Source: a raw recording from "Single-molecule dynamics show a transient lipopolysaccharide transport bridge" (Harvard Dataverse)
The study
The authors use single-molecule TIRF microscopy of bacteria (inferred to be live Escherichia coli) with one dye-labelled subunit (LptA, B, C, D or E) of the machine that carries lipopolysaccharide from inner to outer membrane. Other recordings in the collection test induced LptC variants or LpxC inhibition.

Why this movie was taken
It is one of several 0.1 s-per-frame recordings made for tracking labelled subunits in untreated cells; nobody chose it for what it shows. Yellow to white is LptC, the inner-membrane-anchored subunit (tag and dye unknown). Blue is cell bodies from one inverted phase-contrast still taken about 18 s earlier and repeated in every frame, so it cannot show change and may be slightly offset. The movie is 150 frames, 0 to 15.2 s, the start of a 41 s recording, with no recorded stimulus. The field is a spot-rich 30.7 µm crop, 0.080 µm per pixel. It is lightly smoothed and background-subtracted, with fixed contrast and no bleach or drift correction. Only the coverslip side of cells is lit; spots can vanish by bleaching, blinking or leaving the lit zone, and some may be dye on the glass.

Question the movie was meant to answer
How do individual labelled LptC spots behave over time in untreated cells, and where do they lie relative to the cell bodies?

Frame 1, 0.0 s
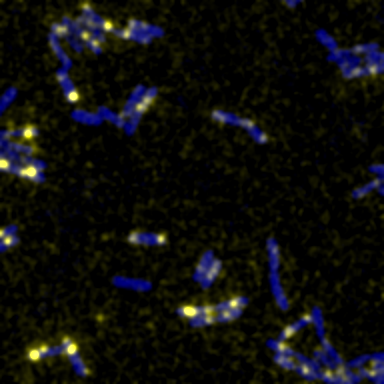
The cells are probably live *E. coli*, whose two-membrane envelope needs constant delivery of lipopolysaccharide (LPS) to its outer surface. In other work, the ATPase LptB with LptF and LptG pulls LPS from the inner membrane and passes it through LptC, which is anchored there by a single helix, to a periplasmic bridge of LptA that ends at LptD and LptE in the outer membrane. A bridged LptC should be held nearly still, whereas an unbridged one should diffuse through the inner membrane, often far enough in 0.1 s to blur. Tracking labelled LptC therefore probes how long molecules stay confined, though mobility alone cannot prove a bridge.

At this first moment, detectable LptC lies almost entirely on cell bodies and is shared unevenly among them: some cells carry several spots, while a few isolated rods show almost none, perhaps because of patchy labelling or earlier bleaching. LptC sits along the cell flanks as well as near ends, including both poles of one short rod. The brightest spots may hold several molecules, and the weak signal elsewhere on cells could be moving or out-of-focus LptC. A rare spot away from any cell is probably dye on the glass. One frame cannot yet separate held from mobile molecules.

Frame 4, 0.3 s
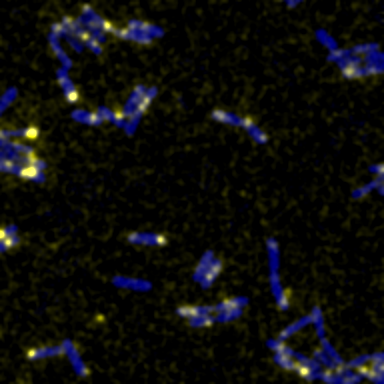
LptC already behaves in at least two ways. Some molecules stay put: the bright spot at the free end of the cell chain keeps its place and brightness throughout, as expected if LptC is held in a bridge, though clustering or trapping at a pole would look the same for so short a time. Other LptC is probably mobile. A bright spot near one cell end creeps about 0.3 µm toward the tip, and new spots emerge by 0.3 s on two neighbouring cells that had shown little there, perhaps as diffusing molecules slow down, enter the lit zone or leave a dark state.

Label also disappears: the bright spot where two bent cells meet is lost between 0.1 and 0.2 s, fast enough for bleaching or blinking, although departure is possible. The long isolated rod gains signal at one end, so its earlier darkness did not mean it lacked label; the short dark rod stays empty. The off-cell spot stays fixed, supporting dye on glass.

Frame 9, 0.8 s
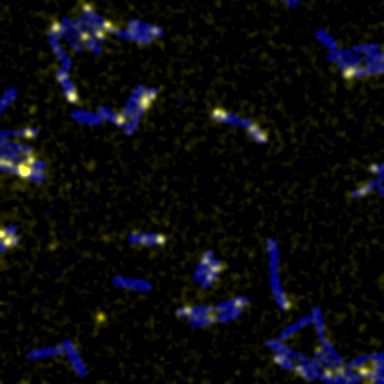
LptC confinement now shows both persistence and abrupt endings. The spots at the free end of the cell chain and at one pole of the short rod keep their places through 0.8 s, so confinement there outlasts many camera exposures. At the free pole of the bent pair near the off-cell spot, by contrast, LptC stays bright through 0.5 s and is absent from 0.6 s onward. A flank spot on another cell is likewise lost between 0.7 and 0.8 s. Such sudden losses suggest one dye, or very few, bleaching or blinking, so they cannot be read as a bridge coming apart.

The bright tip spot near the left-edge cluster instead fades over several frames, probably because several labelled molecules share it. Elsewhere, LptC drawn out along a flank in the side-by-side pair gathers into a compact spot by 0.6–0.7 s, then spreads slightly by 0.8 s. This may be a mobile molecule pausing briefly, although overlapping molecules could look the same. The short dark rod stays empty.

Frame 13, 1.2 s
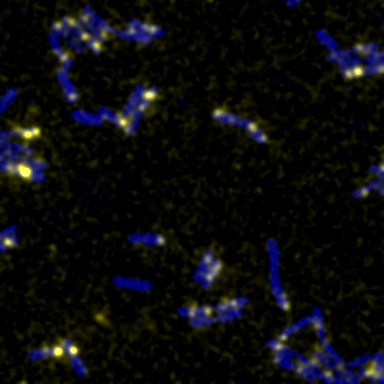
Mobile LptC is probably coming to rest along and near cell ends. In the side-by-side pair, the flank spot at 0.8 s is smeared at 0.9 s, then LptC appears as a compact spot about 0.6 µm away at the cell end and stays there to 1.2 s. One molecule diffusing and then being trapped, by a bridge or otherwise, would look like this, as could one spot vanishing while another appears.

The bent pair, dark at 0.8 s, regains LptC: a faint patch on one arm near the bend sharpens into a bright spot by 1.1 s, and a second brightens on the other arm by 1.2 s. Its darkness therefore did not mean its label was exhausted.

LptC at the free end of the chain trailing from the large cluster dims at 1.0 s without shifting, as if one of several dyes went dark while others stayed confined. The brightest left-cluster spot holds still. The off-cell spot keeps its place and, within frame-to-frame noise, its brightness.

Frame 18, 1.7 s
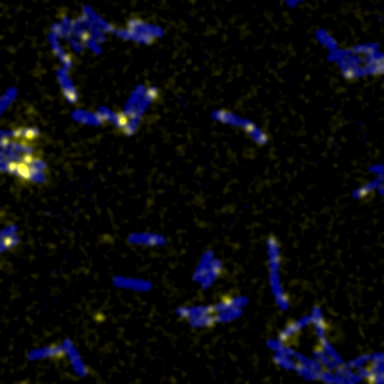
LptC appears to switch between confined and mobile behaviour within one cell. In the bent pair, the two compact spots at 1.2 s give way to elongated signal near the bend, which by 1.5 s is drawn out along one arm toward its far tip. Nearly all is gone at 1.6 s, and a faint patch remains at 1.7 s. Molecules leaving confinement and diffusing would fit, but the loss itself could be bleaching, blinking or blur from fast movement.

Elsewhere confinement persists. In the side-by-side pair, LptC holds the outer end while dimming, and the spot where the pair meets its neighbour brightens in place. The brightest left-cluster spot also stays, and another beside it lasts from 1.5 s. The short rod's polar signal weakens and lies farther inward by 1.7 s, so that confinement may be ending.

The off-cell spot stays fixed and steady. If it is dye on the glass, it shows how still an immobile label looks here, so the shifts of several tenths of a micrometre on cells are not measurement scatter.

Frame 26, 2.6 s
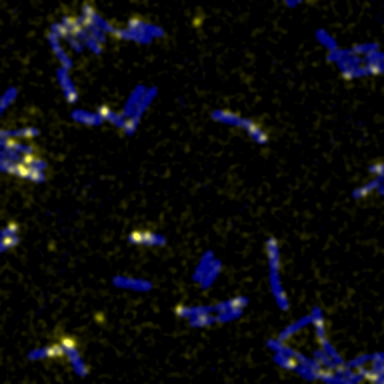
LptC confinement ends in some places and starts or becomes visible in others, with no change common to all cells. In the side-by-side pair, LptC at the outer end is nearly gone by 1.8 s, and the bright spot where the pair meets its neighbour fades by 2.0 s. Meanwhile weak LptC at the neighbour's other end sharpens into a compact spot by 2.4 s and stays. A molecule crossing that cell could explain this, but signal was already there at 1.7 s, so separate molecules are at least as likely.

The brightest left-cluster spot drops sharply between 2.2 and 2.4 s, leaving several dimmer spots, which supports multiple dyes there. The short rod gains a bright spot at the pole opposite its weak signal by 2.6 s, and the bent pair brightens at its bend from 2.4 s. LptC may have slowed there, but a new off-cell spot, fixed from 2.4 s, shows that dye can also simply appear. LptC at the chain's free end still holds its place, now across 2.6 s.

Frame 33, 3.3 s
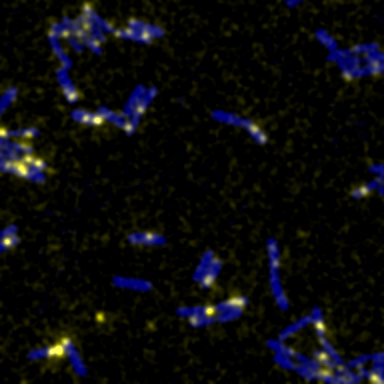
LptC is probably pausing briefly in many cells, with confined sites forming and dissolving within a few tenths of a second. On the rod end-to-end with the side-by-side pair's neighbour, LptC appears at 2.7 s, brightens to 2.9 s, then resolves into dimmer spots by 3.1 s. Several molecules overlapping and then separating would fit, though blinking could contribute. The neighbour's compact end spot, present since 2.4 s, fades by 3.2–3.3 s.

The short rod loses its bright polar spot by 3.1 s, keeping one weaker spot nearer mid-cell; whether a molecule moved inward or bleached is unclear. In the bent pair, LptC signal shifts from the bend to the adjoining arm. A compact cell pair that was lit until 1.5 s and then went dark gains a steady spot at one end from about 3.0 s.

The off-cell spot that appeared by 2.4 s is gone by 2.8 s, so dye kinetics alone can mimic short dwells. LptC still holds at the chain's free end and in the left cluster, and by 3.1 s a site near the top corner of the lower-right cell network is occupied and bright.

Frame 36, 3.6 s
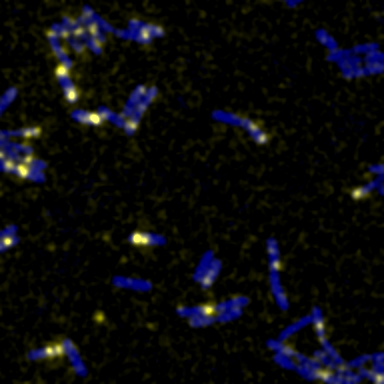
LptC becomes concentrated at new places within about 0.1 s, including a cell junction and a pole. Where the last two cells of the chain meet, a spot appears at 3.5 s and is bright by 3.6 s, while LptC at the free end still holds. That is consistent with a mobile molecule stopping there, though recovery from a dark state is equally possible.

The short rod has one mid-cell spot through 3.4 s, then a second near one pole, and by 3.6 s a bright close pair at that pole. One molecule moving cannot explain two spots, so more label has become detectable. On the cell at the right edge, smeared LptC gathers at the tip, as expected if a diffusing molecule were captured.

Losses continue: spots in the upper-right cluster fade by 3.6 s, and one at the left cluster's outer edge goes by 3.4 s. The left cluster's brightest spot holds, and the short dark rod stays empty.

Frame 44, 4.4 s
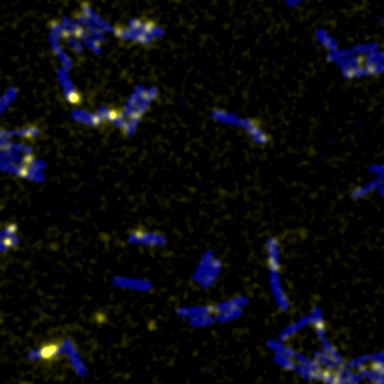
LptC probably stays confined in some cells while moving along the membrane in others. On the rod at the outer end of the side-by-side pair's row, a spot dims in place from 3.6 to 4.4 s. Meanwhile another emerges on the adjoining neighbour by 3.9–4.0 s, then lies about 0.7 µm farther along that cell by 4.3 s and sharpens. A molecule moving and then being held would fit, though two blinking molecules could mimic it. The first spot persists, so it was not simply displaced; if division is complete, LptC could not cross between these cells anyway.

The chain-junction spot fades from 3.7 s and is gone by about 4.1 s, whereas LptC near the free end persists and brightens. The short rod's two spots separate clearly at 4.0 s, then fall to weak signal by 4.4 s. The bent pair's signal rises at 3.9 s, falls at 4.1 s and rises again, suggesting several molecules converging or blinking. The left cluster's brightest site dims but remains occupied.

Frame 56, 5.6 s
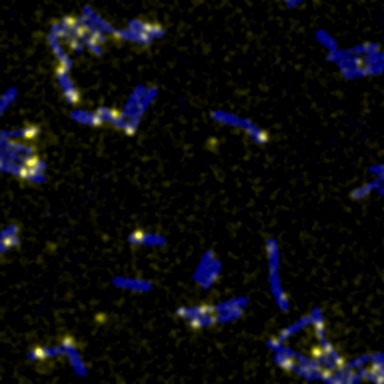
LptC in the bent pair probably diffuses outward along one arm and is then held. The bright, elongated patch on that arm at 4.4 s resolves at 4.7 s into two spots about 1 µm apart, which close up near the free tip by 5.1–5.2 s, roughly 0.9 µm outward of the old patch. At least two molecules moving and then stopping close together would fit. The bend lights up separately by 4.6 s, while the patch is still intact and more than 1.5 µm away, so different label, perhaps in the other cell, is more likely than a molecule from the patch. Both sites then hold position while dimming, as expected if held molecules partly go dark.

In the short rod, LptC stays near one pole while a second spot, visible at 4.8 s, lies closer by 5.0–5.2 s and is lost by 5.4 s. The polar spot is bright at 5.6 s, so merging is possible but not shown.

LptC reappears at the chain junction by 5.4–5.6 s, about where it vanished earlier: recapture or blinking would fit. The free-end spot persists but dims. A new off-cell spot, fixed from 5.2 s, again shows that appearance alone does not mean capture.

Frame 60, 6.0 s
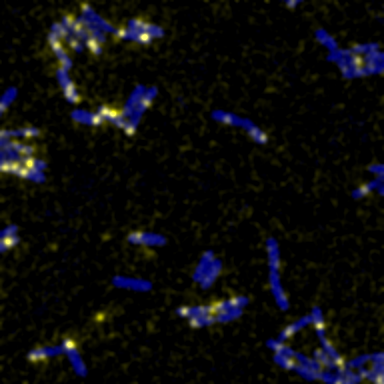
LptC in the left cluster probably occupies more confined sites along one membrane while holding only briefly elsewhere. On the lowest occupied cell, spots bunched near one end at 5.6 s become a row along the flank by 5.9 s, and this persists at 6.0 s beside the brightest, still fixed spot. Several molecules spreading and then stopping would fit, although blinking could light separate ones. On a neighbouring cell, LptC sharpens at the end by 5.8 s, smears at 5.9 s and dims farther inward by 6.0 s, as expected for a short pause followed by renewed diffusion.

In the side-by-side pair (the upright parallel cells near the chain's free end), diffuse flank signal at 5.7 s condenses into a spot by 6.0 s, suggesting capture or slowing.

The junction spot drops by 5.7 s, so its second appearance was also brief. LptC at the free end resolves into two sites, supporting multiple molecules there. The bent pair's outer spot fades and elongates while its bend brightens; direct transfer is not visible.

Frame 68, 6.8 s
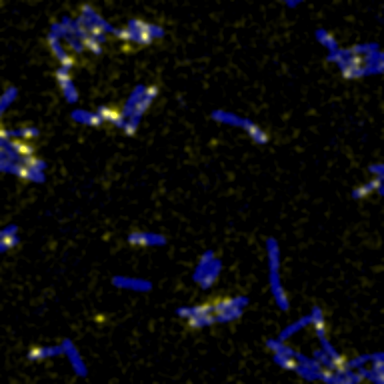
LptC probably leaves some long-occupied sites while molecules settle at others. The left cluster's brightest spot, still distinct at 6.1 s, merges into neighbouring signal at 6.3 s and is no longer resolved as the same site; the flank row thins to one main spot. On an adjacent cell a weak spot at 6.5 s is bright by 6.7 s, more likely another molecule slowing or lighting up than a transfer between cells.

In the chain's last cell, the free-end site, occupied since the start, gives way after about 6 s: LptC spreads along the flank at 6.1 s, dims, and by 6.8 s is concentrated on both sides of the junction. Release, diffusion and recapture would fit, as could loss of several dyes there. One upright parallel cell shows LptC smearing along its flank, then compacting at the tip.

The bent pair loses its bend spot by 6.3 s while the outer spot brightens. They lie more than 2 µm apart, too far for typical membrane diffusion in that time, so different molecules are likely. A bright pair of sites on the cell between the chain's end and the upright cells persists.

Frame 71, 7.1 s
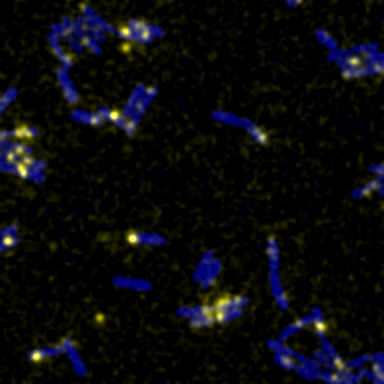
LptC probably comes to rest at one pole of the short rod while confinement ends at the chain junction. In the short rod, LptC is dim and drawn out along one half at 6.9 s, gathers at the pole by 7.0 s with weaker signal farther in, and is a single bright polar spot by 7.1 s. Capture of diffusing molecules would fit, though recovery from a dark state could add to the brightness.

At the junction, LptC in the last cell breaks into faint spots along the flank at 6.9 s, and LptC across the junction smears and dims from 7.0 s, so both dwells were brief. On the cell beside the upright pair, one of the two bright sites is lost by 6.9 s; the other holds, suggesting independent molecules.

In the left cluster's uppermost cell, LptC at the inner end fades as another spot appears about 1 µm away within 0.1 s, probably too far for one membrane protein. The bent pair's outer spot holds.

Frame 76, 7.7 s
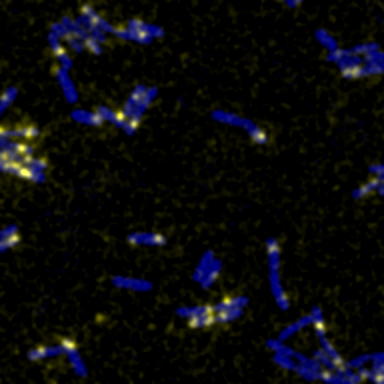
LptC in the cell beside the upright pair probably is not anchored at a fixed point: its bright spot creeps about 0.4 µm toward that pair over 0.6 s while dimming. This could be slow diffusion or loss of one dye in an unresolved group, and it weakens my earlier reading that the spot simply holds. LptC in the upright pair smears near the base, then is compact there by 7.3 s, consistent with slowing or capture.

In the short rod, the bright polar signal drops at 7.2 s as LptC appears near the other pole, about 2 µm away. That is too far for typical membrane diffusion in 0.1 s, so separate molecules are likely. In the bent pair, the outer spot likewise drops abruptly while the bend brightens and then holds.

The left cluster's uppermost cell briefly concentrates LptC at 7.2 s, then shows separated sites. Its lower cells dim, then regain many spots by 7.5 s. An off-cell spot vanishing at 7.3 s shows how dye loss can mimic release.

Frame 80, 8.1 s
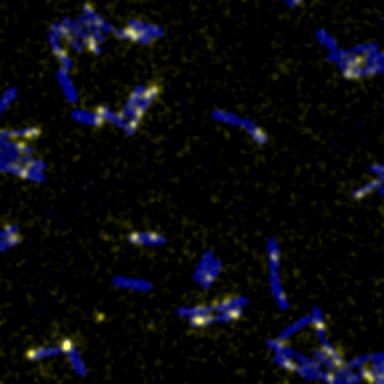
LptC in the bent pair probably pauses at an outer pole: signal stretched along the arm at 7.7 s lies about 0.8 µm farther out, at the tip, by 7.8 s, then stays there and is bright from 8.0 s. Diffusion followed by a brief hold would fit, though a second dye lighting up at the tip could look the same. LptC at the bend remains in place and brightens, so this site is still occupied.

Confinement ends in the cell beside the upright pair, where the creeping spot drops sharply at 7.8 s and is nearly gone by 7.9 s, as expected for dye loss or fast release. Where that cell's other end meets the next rod, LptC brightens as one elongated patch by 8.0 s, then resolves into two spots, suggesting separate molecules in the two cells. The upright pair keeps its base spot and gains LptC at one tip.

In the small cell group at the left edge, a bright spot that had held one place since the start is lost at 7.7–7.8 s; bleaching after a long dwell is as likely as release. The left cluster's lower cells lose most spots by 7.9 s, while the main one dims in place, favouring bleaching or blinking of several dyes over departure.

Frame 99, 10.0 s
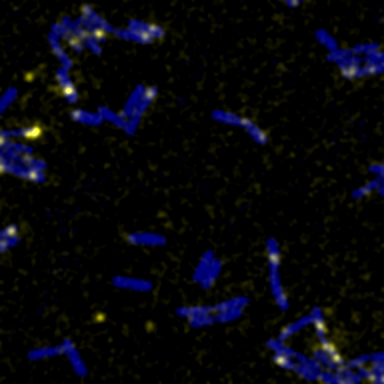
LptC confinement probably ends in several cells while other sites remain occupied. In the bent pair, the outer-tip signal is gone by 8.4 s, after a dwell of only a few tenths of a second. The bend spot persists to 8.7 s, dims, is lost by 9.2 s and returns weakly at 9.5–9.8 s. Bleaching or release could explain the loss, but the return at the same place favours blinking or a reused site.

In the short rod, two LptC sites give way to one bright polar spot by 8.4 s. A second spot reappears by 8.9 s and drifts about 0.7 µm toward the first by 9.7 s, as expected for a slowly diffusing molecule. Both are gone 0.1 s later; independent bleaching would rarely be so well timed, so movement out of the lit zone is possible.

In the left cluster's lowest cell, a bright spot at 8.7 s lies about 0.7 µm farther outward by 9.0 s, possibly a diffusing molecule; it is gone by 9.4 s. LptC at the uppermost cell's outer end instead brightens and holds from 9.4 s.

The junction between the upright pair's neighbour and the next rod empties by about 9.1 s. In the chain's last cell LptC returns from 9.7 s, but about 0.7 µm inward of the free-end site. A new off-cell spot again warns that appearance alone does not show capture.

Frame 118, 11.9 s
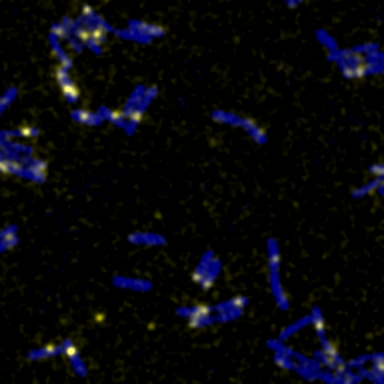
LptC confinement ends at one of the steadiest sites in the field, while cells that had gone dark become occupied again. In the left cluster's uppermost cell, a spot near the outer end had kept its place for at least 9 s, as still as dye on glass, and loses most of its brightness between 11.0 and 11.1 s. So abrupt a loss fits one dye, or very few, bleaching or leaving. A separate spot remains farther out, and by 11.9 s LptC lies about 0.5 µm inward of it, near the lost site.

The losses by 10.0 s did not exhaust the cells' label, although total on-cell signal is about a third below its first second. In the chain's last cell, LptC gathers into one of the field's brightest spots from 11.3 s. In the cell beside the upright pair, drawn-out signal at 10.6 s becomes a compact spot by 11.0 s and stays to 11.9 s within about 0.2 µm. This fits a diffusing molecule being captured, by a bridge or otherwise. A second spot stays near the upright pair's base from 11.3 s.

In the bent pair, LptC reappears near the bend by 10.3 s and remains there, while the adjoining arm shows changing sites. Recapture or recovery from a dark state would fit. The next rod in the row and the compact pair also regain LptC. The short rod's spot at 10.6 s is brief; the short dark rod remains empty.

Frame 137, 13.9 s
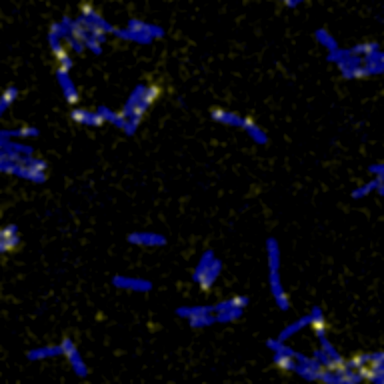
LptC probably roams within limited membrane stretches between brief holds. In the curved isolated rod, a spot near one end at 12.1 s moves about 1 µm along the cell by 13.2 s and returns by 13.7 s, in steps small enough to follow frame by frame, as expected for one diffusing molecule. In the cell beside the upright pair, LptC alternates between compact and smeared, wanders about 0.7 µm toward one end by 12.6 s and about 1.1 µm back by 13.5 s, then fades, so its earlier capture there was only a temporary hold. In the left cluster's uppermost cell, a compact spot becomes drawn out, compacts about 0.7 µm farther out by 12.5 s, and lies inward again, dimly, at 13.9 s.

In the bent pair, three separated sites are occupied at 12.9 s. Two are gone by 13.3 s, while the one at the arm's tip dims, recovers and is lost by 13.9 s. In the left cluster's lower cells, an intense spot vanishes by 12.9 s and reappears at nearly the same place at 13.6 s, favouring blinking or a repeatedly used site over permanent bleaching.

One upright cell's tip gains LptC, whereas the short rod empties. In the lower-right network, the site near its top corner stays occupied throughout, as it has since about 3.1 s. In nearly 11 s it moves no more than dye on glass does, so a bridge-held LptC and stuck dye are both possible.

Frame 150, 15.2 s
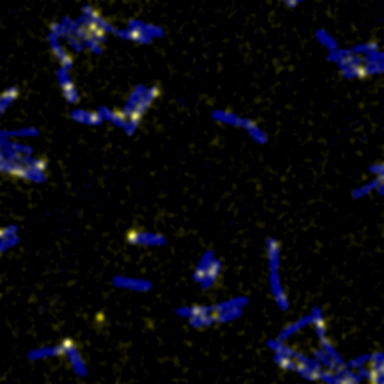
LptC keeps cycling through short confined states to the end, probably alternating between held and diffusing. In the last rod before the gap in the chain, LptC at the pole gives way by 14.3 s to a spot about 1 µm inward, which then holds near mid-cell to 15.2 s. Release, diffusion and recapture would fit, though a weaker spot nearer the pole from 14.5 s shows that more than one molecule is present.

In the left cluster, the uppermost cell's LptC brightens at 14.1 s and is lost by 14.8 s. Below it, an outer-end site lit from 14.3 s brightens, then dims but persists, and an intense flank spot at 14.8 s disperses within 0.2 s. The short rod, empty at 14.1 s, regains LptC at both ends, then brightens at one pole; the bent pair regains its bend spot. The short dark rod stays empty.

The lower-right corner site, held for about 11 s, is lost within 0.1 s at 14.1 s, as when one dye goes dark. Signal returns at the same place from 14.4 s and is bright at 15.2 s, so blinking or reuse of the site is likelier than a bridge coming apart for good. The off-cell spot, in place since the start, also goes dark at 14.9–15.0 s and returns, showing that neither a long dwell nor a sudden loss alone can identify a bridge.

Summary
LptC is the inner-membrane link that passes lipopolysaccharide to the LptA bridge. In other work the bridge spans to LptD and LptE, so bridged LptC should be nearly immobile and free LptC should diffuse. Over 15.2 s in these untreated cells, labelled LptC appears in both states. A few sites held for many seconds: the chain's free end (0 to about 6.2 s), a spot in the left-edge cell group (0 to 7.7 s), one near the end of the left cluster's uppermost cell (at least 9 s, lost at 11.1 s) and a lower-right network site (3.1–14.0 s). The last three moved no more than an off-cell spot that is probably dye on glass. Most holds were short: about three-quarters of the on-cell spots that could be followed for at least three frames were followed for less than 1 s, though bleaching, blinking and overlap shorten this. Most spots lasting 1 s or more wandered more than fixed dye, typically by 0.1–0.2 µm, although overlapping molecules add to this. Other LptC smeared along flanks and then compacted, as in the side-by-side pair at 0.8–1.2 and 6.0 s. Cells that went dark often regained LptC, such as the bent pair by 1.2 s and 10.3 s. Mean signal on cells fell by about a third, mostly in the first second and after 7 s, probably partly by bleaching. No coordinated change crossed the field, as expected without a stimulus.

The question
The movie answers this partly. Location is the clearer part: most detectable LptC lies on cell bodies, at poles, junctions and flanks (0.0, 2.6, 5.6, 8.1 and 15.2 s), within the limits of an earlier still. Behaviour is mixed: LptC stays fixed, creeps, smears or disappears abruptly, and some cells probably switch between held and mobile states (0.8–1.2, 6.0–6.8 and 12.1–13.7 s). Molecular identity across blinks or overlaps is uncertain, so dwell times and release cannot be read by eye. Off-cell spots also appear, persist and vanish; one held its place throughout, went dark at 14.9 s and returned. Neither long dwell nor sudden loss therefore proves bridge assembly or disassembly.

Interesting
1. LptC repeatedly occupies the bent pair's bend and one short-rod pole; both are lit at 2.6, 5.6 and 15.2 s. These could be preferred trapping sites, but membrane geometry or blinking might explain them. Confidence is low to moderate. Compare summed localisations with a freely diffusing membrane protein, and with a bridge-defective LptC.

2. The short dark rod stays empty in every frame while the nearby short rod is repeatedly labelled. It may express little tagged LptC, label poorly, be inactive or lie outside the lit zone. The absence is clear, but the cause is unknown. Relabel and test with widefield imaging, an expression reporter and a viability dye.

3. LptC can be followed travelling about 1 µm out and back along the curved isolated rod (12.1–13.7 s) and similarly in the neighbour of the side-by-side pair, with a smaller shift of about 0.7 µm in the left cluster's uppermost cell. Slow or repeatedly interrupted diffusion could explain this; neighbouring blinking molecules are less likely where the steps are small and continuous. Confidence is moderate for movement and low for capture. Test with sparser, photostable labelling, faster tracking, fixed-cell blinking controls, and co-imaging with LptA or LptD.

